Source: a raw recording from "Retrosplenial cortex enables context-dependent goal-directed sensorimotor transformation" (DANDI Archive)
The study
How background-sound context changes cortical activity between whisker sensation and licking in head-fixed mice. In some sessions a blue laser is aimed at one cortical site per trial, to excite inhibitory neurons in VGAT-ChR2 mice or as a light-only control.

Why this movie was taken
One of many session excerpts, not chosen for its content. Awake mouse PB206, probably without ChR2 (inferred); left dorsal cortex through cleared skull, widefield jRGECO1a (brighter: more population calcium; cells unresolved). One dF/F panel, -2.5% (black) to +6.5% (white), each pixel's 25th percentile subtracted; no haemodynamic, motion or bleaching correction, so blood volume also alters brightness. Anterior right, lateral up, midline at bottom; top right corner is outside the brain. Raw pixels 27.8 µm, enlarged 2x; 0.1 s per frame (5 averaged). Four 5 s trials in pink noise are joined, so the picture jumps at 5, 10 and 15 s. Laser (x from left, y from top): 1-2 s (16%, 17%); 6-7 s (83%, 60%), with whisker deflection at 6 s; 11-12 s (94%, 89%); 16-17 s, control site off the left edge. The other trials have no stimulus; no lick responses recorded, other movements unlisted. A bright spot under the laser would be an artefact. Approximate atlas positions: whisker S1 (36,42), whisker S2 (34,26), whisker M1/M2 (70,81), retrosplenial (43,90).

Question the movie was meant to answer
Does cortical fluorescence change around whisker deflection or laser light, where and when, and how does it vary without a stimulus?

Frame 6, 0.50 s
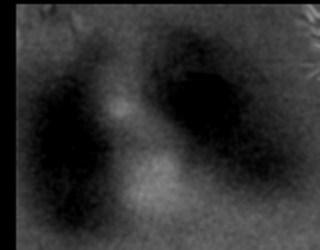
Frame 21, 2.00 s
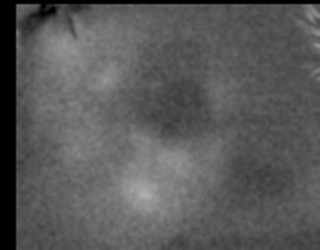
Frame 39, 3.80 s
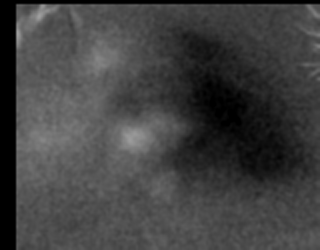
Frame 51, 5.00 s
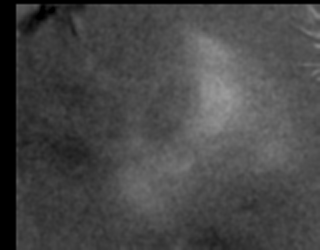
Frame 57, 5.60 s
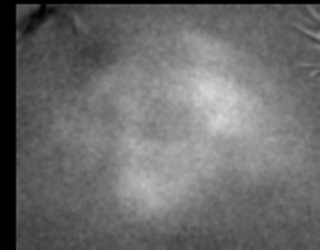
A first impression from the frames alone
Limb-trunk cortex and the neighbouring face pocket behave like a push-pull pair. Seen: when limb-trunk cortex is active, a compact pocket anterior to whisker S1 stays relatively dim, often with a brighter rim (1.1, 2.0-2.2, 5.1, 7.4, 9.0-9.6, 14.6-14.7, 18.1 s). When the pocket or its close neighbours fire, limb-trunk cortex is relatively dim (13.6, 17.1, 17.6, 19.3 s). The pocket is thus close to where the strongest face bursts occur, so it is not merely unlabelled or inactive tissue. Exceptions exist: both are moderately active at 5.6 s, and the burst is broad at 14.2 s. Earlier notes describe these lulls singly, not as a reciprocal rule. Inference: lateral inhibition between body maps, thalamic gating, or alternation between limb and face behaviours. The absolute level of the dim partner is often only slightly below its surroundings, so local contrast could exaggerate the effect.

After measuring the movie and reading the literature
Limb and face cortex loosely coupled, not push-pull
In four short trials from one mouse, the cortical areas for limbs and trunk and for mouth and face often brightened at different moments, but neither was usually dimmer than normal when the other was bright, so they look loosely linked rather than opposed.

Three tests the push-pull claim needs could not be run: regression on face and limb video, silencing with enough trials, and many trials with haemodynamic correction. Those that could be run mostly went against it.

The stills are described fairly. When limb-trunk cortex glows at 9 or 14.6 s a sharp pocket in the face map is dimmer, and when the face map bursts at 13.6 or 19.3 s the limb patch is quiet. The pocket is live cortex, exceeding 6%.

The rule fails when every frame is used. Raw correlation is +0.21, positive in 4 of 4 trials and at 36 of 36 pocket positions. Both sites are in their top quartile in 13 frames, with 12.5 expected. Across all 35 limb-bright frames the pocket is slightly above its usual level, and across all 24 pocket-bright frames the limb patch is at its usual level; other cut-offs agree. At steep rises the partner falls in 2 of 4 limb events and 4 of 9 pocket events. Removing wS1, visual, posterior or retrosplenial activity leaves -0.07 to +0.11. An injected moderate antagonism showed as a negative correlation; a weak one did not.

Some measurements go the other way. Removing whisker M1/M2 activity gives -0.38 here and -0.42 in the same mouse's other clip, and about -0.5 at a nearby position. That area correlates with both sites, the step turns 29% and 23% of matched pairs negative, and 0 of 4 clips from other mice show a comparable value. I keep it as a one-mouse lead. Coupling is also unusually weak for the distance, in the lowest 0.7% of pairs, though none is negative.

In the other movies raw coupling is positive in 5 of 5. A poorly coupled face patch recurs in 3 of 5.

The processing could contribute. The grey scale and chosen stills exaggerate contrast; percentile subtraction cannot change a correlation; clipping matters little (+0.22 without it); 0.1 s averaging would hide faster exchange, and uncorrected blood volume could hide slight antagonism.

The best account is two loosely coupled body maps over a shared signal. That looseness is measured in this clip; separate limb and face movements as its cause are untested. The source paper maps baseline tongue-jaw S1 correlations, which I could not view. The nearest paper opened, PMC8285666, reports a learned, stimulus-locked fall in orofacial cortex. Nothing new is established.

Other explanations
1. Real lateral inhibition or thalamic gating, hidden by a shared signal (about 8%). For: r given M2 is -0.38 and -0.42 in 2 of 2 PB206 clips, reaching -0.52 at a nearby position in both; it lies at the 3rd-5th percentile of distance-matched pairs. Given RSC, -0.18 and -0.26 at one of three positions, both intervals below zero. Against: M2 correlates with both sites (0.73, 0.58), so removing it can create the sign; 29% and 23% of matched pairs also turn negative. With wS1+visual, none of three positions is clearly negative in either clip. In 4 of 4 clips from other mice no comparable value (-0.11, 0.17, 0.14, 0.21). Mechanism untested.
2. Alternation of limb and face behaviours as a true anticorrelation (about 8%). For: separate bouts at 9-10 and 12.5-14.2 s; limb fell at 3 of 3 pocket rises in 16214439, whose trial 4 has partials down to -0.85. Against: no negative raw r and chance overlap here. Untested without video.
3. Selected stills and local contrast: why the rule was perceived, and part of the best explanation. Using all frames removes it. Field-mean removal gives -0.59 and turns 51% of matched pairs negative; even so the pair ranks in the lowest 3%, which again shows weak coupling.
4. Blood volume: slow shared signal may mask antagonism; uncorrectable here. It does not make the pocket inactive (it exceeds 6%).
5. Laser light: dropping laser frames gives +0.10, not a negative r.

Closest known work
Nearest opened: PMC8285666, Esmaeili et al. 2021. In expert delay-task mice activity falls briefly in tjS1/tjM1 after whisker deflection, then rises in areas including limb/trunk. Same areas, with tjM1 spiking; differs in being stimulus-locked and learned, not a spontaneous reciprocal rule.
PMC13313688 (opened): the source; baseline tjS1 seed maps, about context.
PMC7179949 (opened): LocaNMF, separate S1 upper-limb and mouth components and consistent correlation maps; no push-pull claim in the passages read.
PMC4923135 (abstract only): global signal regression may create spurious negative correlations.
Left as new: nothing established; only the M2-conditioned lead in one mouse.

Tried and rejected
36 pocket positions: no negative raw r in 6 of 6 movies. Lags: limb leading by 1 s gives -0.26 here but +0.28 in the same mouse's other clip, and -0.20 to +0.38 elsewhere. High-pass and derivatives: no antagonism (0.08, 0.23). Seven control sets: p below 0.05 only with M2 in both PB206 clips and with wS1+visual+M2 in one (16214441, -0.20, p = 0.036; main -0.18, p = 0.066); in 16214439 wS1+wS2+posterior gave -0.22 (p = 0.096); single trials here reach -0.51. Pocket-bright frames in 16214439: at the top 20% and 10% the limb is lower than otherwise (0.37 vs 1.03; -0.05 vs 1.06), but higher at the top 30% and at two nearby positions. Global-mean removal: negative by construction. Silencing: one trial in inferred VGAT-ChR2 mouse PB187 with the laser on limb-trunk cortex; pocket 1.33% before, 1.95 and 1.57% during, neighbouring cortex 1.81 to -1.04%, anterior rim 1.55 to 4.48%. With n = 1, a whisker stimulus, licking and light artefact, it decides nothing.

